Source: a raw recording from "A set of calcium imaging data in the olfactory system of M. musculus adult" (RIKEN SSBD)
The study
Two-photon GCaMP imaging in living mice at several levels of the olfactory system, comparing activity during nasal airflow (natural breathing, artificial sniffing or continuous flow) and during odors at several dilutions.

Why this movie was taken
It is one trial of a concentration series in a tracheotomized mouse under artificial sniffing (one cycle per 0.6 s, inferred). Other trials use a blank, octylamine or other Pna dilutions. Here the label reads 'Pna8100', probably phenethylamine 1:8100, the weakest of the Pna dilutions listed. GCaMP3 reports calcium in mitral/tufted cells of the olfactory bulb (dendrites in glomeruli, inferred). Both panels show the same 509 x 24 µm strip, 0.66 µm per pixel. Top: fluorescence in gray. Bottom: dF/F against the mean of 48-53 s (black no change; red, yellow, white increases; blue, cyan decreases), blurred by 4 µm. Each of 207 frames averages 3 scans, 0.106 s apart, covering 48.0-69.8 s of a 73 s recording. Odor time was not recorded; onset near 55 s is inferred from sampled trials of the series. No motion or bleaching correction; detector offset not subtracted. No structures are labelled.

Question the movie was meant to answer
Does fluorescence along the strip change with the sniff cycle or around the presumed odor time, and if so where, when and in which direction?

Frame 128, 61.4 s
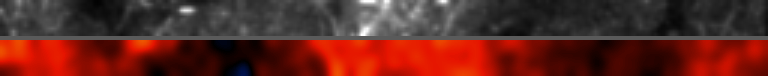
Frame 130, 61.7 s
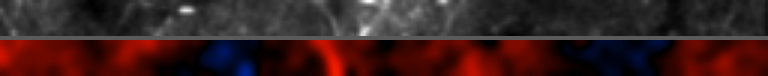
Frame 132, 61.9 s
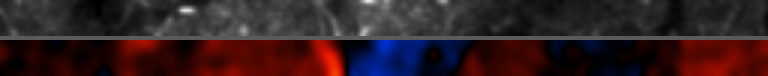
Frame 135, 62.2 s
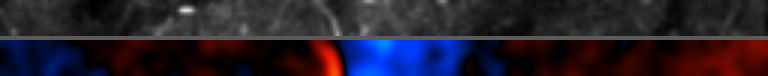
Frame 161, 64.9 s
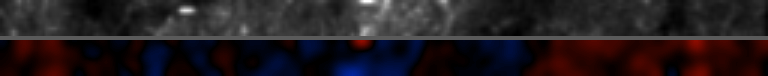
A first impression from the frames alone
After the response, one glomerulus-like domain temporarily loses its airflow rhythm, while an equally strong responder does not. The middle falls smoothly from above baseline to about 30% below its pre-odor mean near 62.8 s and misses the crests due near 61.9 and 62.5 s. Tissue beyond it still crests at 62.1 s, so the airflow pump evidently kept running. The end domain reached a similar peak (about 70%) but returns to near baseline, so response size alone does not predict the pause. Olfactory sensory neurons are known to sense airflow pressure through the same cAMP cascade they use for odor. One inference is therefore that odor desensitized the receptors' airflow response in the middle (cross-adaptation). The notes report the same undershoot after the other phenethylamine trials, a shallower one with rhythm intact after the blank, and none after octylamine. Local GABA release, presynaptic inhibition or afterhyperpolarization could also silence the tufts.

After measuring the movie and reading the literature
Some glomeruli stop following airflow after odor
In one mouse, most of the smell-processing units (glomeruli) that an odor drove strongly stopped pulsing clearly with each artificial sniff for one to four seconds after the odor ended, while weakly driven tissue in the same view kept pulsing.

The cause cannot be tested here: the movies show mitral/tufted calcium only, in one strip of one mouse, with no sniff, valve or depth record.

What is seen is solid. The nose is ventilated every 0.6 s and each domain pulses at that rate. When the weakest phenethylamine trial ends, the middle domain falls to -0.43 at 62.8 s and its pulse drops from 0.127 to 0.004, averaging 27% over the next second, then recovers with a time constant of 1.2 s. No pre-odor second falls below 93%. Adding a normal pulse to the smoothed trace recovers it in full, so the slope does not hide it. Neighboring domains keep 84-97%, which excludes a pump stop. Lateral shift is at most 0.06 um. Gamma, baseline choice and detector offset do not create the loss, and three-scan averaging could not remove one domain's rhythm alone.

The first reader's contrast holds in this trial: the end domain keeps 85%, its own pre-odor minimum. It does not hold generally, because the same domain falls to 55% and 40% in the other two phenethylamine trials. Nor is octylamine free of the effect. It leaves the middle alone, but the far domain, its strongest responder, drops to 20% and keeps a reduced pulse for about 4 s.

Across six domains and four odor trials, 8 of 10 strong late responses are followed by a pause, against 1 of 14 others; without the possibly duplicate middle-right region, 5 of 7 against 1 of 13. Strength is not the whole rule. The end domain here and an octylamine responder at x 200-320 (75%, no dip) are exceptions, and within the end domain weaker responses have deeper pauses. Rhythm loss and dip also separate: middle-right after Pna 1:900 keeps 25% of its rhythm with a mean of only -0.03. The blank reduces four domains to 76-80%, so flow change or residual odor contributes mildly.

The best reading, inferred, is that the activated channel briefly loses its airflow-driven excitation. Indicator nonlinearity alone does not fit: at nearly the same mean the rhythm is 3% while falling and 71% in recovery. Receptor desensitization to pressure, local GABA and afterhyperpolarization remain open. Dilution and trial order are confounded.

The record has no paper; the probable source, Iwata et al. 2017, was unavailable and may plot these traces. Suppression of excited glomeruli after odor is published (PMC13066794). Left as new is the loss of the airflow rhythm itself, in a domain that changes with the odor. Axon or glutamate imaging with pressure pulses would locate the cause.

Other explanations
Sniff-pump pause: against, simultaneous rhythm in other domains and unchanged frequency; under 3%. Depth shift: no z reference exists; against, domain-limited edges, lateral shift no more than 0.06 um, spot 143 vs 142, and a different domain affected after octylamine; under 3%. Fit bias from the falling slope: rejected by injection. Processing: rhythm ratio does not depend on the baseline or constant offset; without undoing gamma the middle is 29% instead of 27%, and no pixels in the middle are near zero. Averaging 3 scans (0.106 s) against a 0.6 s cycle cannot remove rhythm selectively; light smoothing and the excerpt could not either, though raw 28 Hz data were not seen. Indicator nonlinearity: cannot be sole cause. At -0.27 falling the middle has 3%, at -0.26 recovering 71%; at -0.15 to -0.17, 32% (Pna 1:900) versus 76% (blank). Caveat: falling and recovering phases differ in history, and slow indicator decay may blunt small pulses; 10% as main cause. Field-wide lateral inhibition: against, adjacent domains spared; under 5%. Valve flow change or residual odor: the blank itself gives +0.46 peak and a -0.17 afterdip in the middle and leaves end, between, middle and middle-right at 76-80%, below their pre-odor minima of 89-95%. So a mild reduction occurs without intended odor; this is a real contribution but not the full effect. Dilution and trial order run together and cannot be separated.

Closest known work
Nearest opened: PMC13066794 (passages): two-photon imaging of mitral/tufted dendrites in awake mouse glomeruli; ON-responding glomeruli are suppressed in the OFF period. Same: dips follow excitation in the same glomeruli. Differs: awake, GCaMP6f; in the passages read I found no measurement of airflow rhythm. Left as new: the sniff rhythm itself disappears for one to four seconds, in a domain that changes with the odor. PMC8059884 (opened): mitral/tufted suppression usually accompanied by reduced glutamate input, possibly OSN adaptation or receptor inhibition; suppression measured from odor onset to 0.5 s after offset. PMC7198493 (opened): OMP-lacking olfactory neurons silenced by odor or mechanical stimulation; a knockout effect, and no odor-then-airflow test was seen. PMC13116878 (opened): basal glomerular activity partly airflow-driven. PMC7378796 (opened): sniff-locking without odor. PMC3578271 (opened): OFF and inhibited juxtaglomerular cells. PMC4585128 and PMC5719977 (opened, few matching passages): habituation and adaptation, from abstracts mainly. Connelly 2015 (PMC4299258) was not available.

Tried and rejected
Lateral motion, exact-duplicate frames, saturation and fit bias: rejected. Gamma and black clipping: rejected for the middle; up to 1.4% near-black pixels in middle-right. Matching the dip map inside the middle to the rhythm map: rho -0.37 to -0.54 in Pna trials, but blank and octylamine give similar values, so not diagnostic. One amplitude-versus-mean curve: not followed. Early response as predictor: weaker, -0.71 against -0.88 for late response. A simple strength rule: incomplete, 2 of 10 exceptions at the 0.4 threshold and a reversed order in the end domain. A bright process at x 330-338 stays up until about 64 s during the pause, but also after octylamine without a middle pause, so it is not sufficient. Recovery constants for the far domain did not converge usefully. My first draft said the end domain was not spared in this trial; by the fixed criterion it was.

